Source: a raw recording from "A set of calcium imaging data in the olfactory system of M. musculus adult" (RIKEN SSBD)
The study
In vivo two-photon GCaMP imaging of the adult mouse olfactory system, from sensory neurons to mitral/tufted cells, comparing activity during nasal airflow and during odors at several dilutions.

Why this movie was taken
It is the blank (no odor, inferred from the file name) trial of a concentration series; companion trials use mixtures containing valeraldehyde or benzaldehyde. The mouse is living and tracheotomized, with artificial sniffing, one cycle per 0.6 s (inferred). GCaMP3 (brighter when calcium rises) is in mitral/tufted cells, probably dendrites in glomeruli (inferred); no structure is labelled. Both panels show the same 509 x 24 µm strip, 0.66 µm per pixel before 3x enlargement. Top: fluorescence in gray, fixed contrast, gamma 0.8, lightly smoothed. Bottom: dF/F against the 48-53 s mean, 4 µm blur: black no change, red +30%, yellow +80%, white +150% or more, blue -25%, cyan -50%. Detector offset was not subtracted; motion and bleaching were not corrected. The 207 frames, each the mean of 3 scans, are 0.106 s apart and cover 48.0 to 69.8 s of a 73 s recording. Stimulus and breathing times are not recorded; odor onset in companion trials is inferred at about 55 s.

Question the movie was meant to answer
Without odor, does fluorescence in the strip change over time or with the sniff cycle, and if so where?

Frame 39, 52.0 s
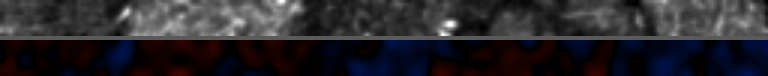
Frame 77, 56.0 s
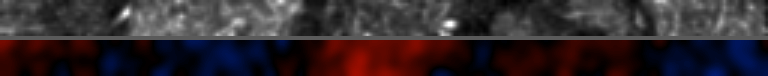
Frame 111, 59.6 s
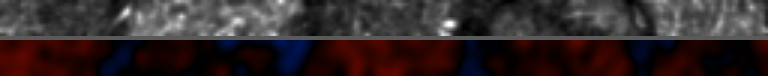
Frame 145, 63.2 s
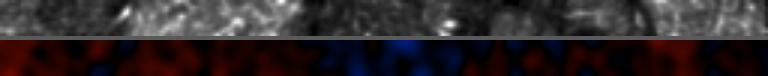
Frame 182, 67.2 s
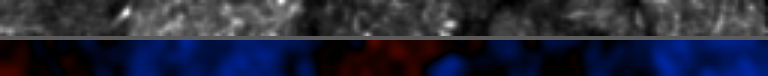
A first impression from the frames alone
A blank trial contains a sustained, sniff-carved calcium episode in the middle domain, timed like an odor response. Seen: after weak cycling of about 4%, this domain shows a slightly larger pulse near 55.3 s. It then pulses with each of about nine sniffs from about 55.8 to 61 s, up to about 18% above average, and returns to weak cycling. The notes place the start at the companion trials' inferred odor onset and the end near their offset. Inference: residual odor in the line, a valve-linked flow change, or a state change locked to the trial could drive one sensitive glomerulus. If so, this blank is not a clean control for that domain. A random spontaneous burst would have to match both ends by chance.

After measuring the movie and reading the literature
A no-odor trial contains an odor-timed response
In the single trial labelled as having no odor, one of five measured patches of a mouse's olfactory bulb was active for about nine sniffs, starting and stopping within about one sniff of when that patch's odor responses typically start and stop; the cause was not tested.

The deciding tests could not be run: there is one blank, no valve-off control, no odor detector and no stimulus record. What follows separates what is seen from what is guessed.

Seen: in 1 of 5 domains of this one blank trial, a dim patch, presumably one glomerulus, cycles gently with the artificial sniff before 55 s. A slightly larger pulse comes at about 55.3 s (5.9%), followed by nine sniffs from 55.7 to 61.1 s peaking at 10-18%, and a return to baseline within two sniffs. All nine exceed every flanking sniff in each of five subregions of the patch, and a free search for boxes ranks this event at 7.3 sd, against at most 2.4 in the other domains. No comparable sustained run occurs in 25 pre-odor windows. Image shift and sharpness do not explain it. Averaging three scans, blurring or the baseline could not create it, but the excerpt starts at 48 s and could hide earlier bursts.

Also seen: the same patch first responds in the same sniff bin (55.48 s) in 3 of 4 odor trials. The blank ends within one sniff of 2 of 4, and before all four.

Inferred: the timing favors a cause locked to the trial, about 70%. Leftover valeraldehyde is disfavored, since at 1:2700 it triples the bright patch, which does not rise here. A general flow change is disfavored, since sniff rhythms in two neighbours keep their amplitude and phase. A trace chemical in the blank channel, or a subtler valve cue, remains. My earlier pattern-correlation argument did not survive expressing the data as dF/F and is withdrawn.

Against this reading: it is one event; it ends early; its sniff phase moves slightly later, whereas the three stronger odor trials move earlier. The bright patch shows its own small jump near 62.6 s, and two other domains may rise weakly. A spontaneous burst keeps about 25%.

The practical conclusion is limited: this one blank should not be assumed a clean control for this one patch. The source paper could not be read. The nearest opened paper, PMC9352350, treats contamination of controls as a known risk; PMC6397952 does so for valve transients, and PMC4254087 describes spontaneous mitral bursts lasting minutes. What is left as new is this single documented case, mainly of technical interest.

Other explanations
1) Spontaneous or brain-state burst, about 25%. FOR: n = 1; ends earlier and has a different sniff-phase shift from most odor responses; B has its own unexplained jump near 62.6 s (2.4 sd, 3 sniffs), close after the window and also possibly trial-locked. AGAINST: 0 of 25 pre-odor windows have a sustained run, though these are only about 7 s each. Chance that one event matches both edges within a sniff is roughly 1%, 5% over five domains (inference, uniform assumptions). 2) Nasal flow change at valve switching, about 15%, counted within trial-locked. AGAINST a general change: B amplitude 0.112 to 0.120, phase -53 to -54 deg; F 0.136 to 0.124, 179 to -175 deg. A steady pressure, humidity or temperature cue sensed by C alone is not excluded. Other valve cues and a mislabelled weak odor trial make up the remaining about 10% of trial-locked. 3) Motion, focus, bleaching or processing, under 5%. AGAINST: negligible shift; sharpness of B 0.0759 to 0.0775 (sd 0.0025) and of the bright spot 0.1741 to 0.1694 (sd 0.0077); no duplicate frames. No structural channel exists to exclude slow axial motion.

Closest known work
Nearest opened: PMC9352350 (passages), which presents blank and solvent controls in glomerular imaging and washes eductors to limit adsorption and inter-trial contamination. Same: contamination of controls is a recognised risk. Left as new: one documented blank in which one of five domains shows an odor-timed episode. PMC13116878 (opened): airflow shapes basal glomerular activity, ambient odor little; slow ratios, not a trial-locked episode. PMC3027679 (opened): imposed nasal flow alters spontaneous rat bulb activity; electrophysiology. PMC6397952 (opened): flows and impedances equalised to minimise valve pressure transients; same technical risk. PMC4254087 (opened): spontaneous respiration-entrained mitral bursts, 50-303 s and asynchronous between neighbours, versus about 5.5 s across a domain. PMC8691435 (abstract only): clean air pulses activate honey bee glomeruli.

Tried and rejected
Withdrawn: the negative column-profile correlations with odor trials (-0.66 to -0.40) were absolute-dF values dominated by the bright domain B. As dF/F they are -0.52 to -0.07, and without B -0.28 to 0.11; inside C -0.14 to 0.41. They neither match nor exclude an odor. Rejected: lateral motion, defocus and duplicated frames, bleaching or global brightness (A, B and F do not follow). The phase drift in a check came from assuming a 0.600 s period and largely vanished at 0.598 s. Not accepted as firm: co-rise of E (1.8 sd, circular p 0.028, same floor as C) and A (1.0 sd); if real, C is not the only responding domain. Processing: three-scan averaging at 0.106 s samples each 0.598 s sniff at 5.65 frames, which can beat the peak heights but cannot lift nine sniff means and then drop them; the 4 um blur and dF/F baseline cannot either, since undivided gray data show the event. The 48.0-69.8 s excerpt hides the rest of the 73 s recording, so similar bursts before 48 s could have been missed; the strip also excludes other glomeruli.

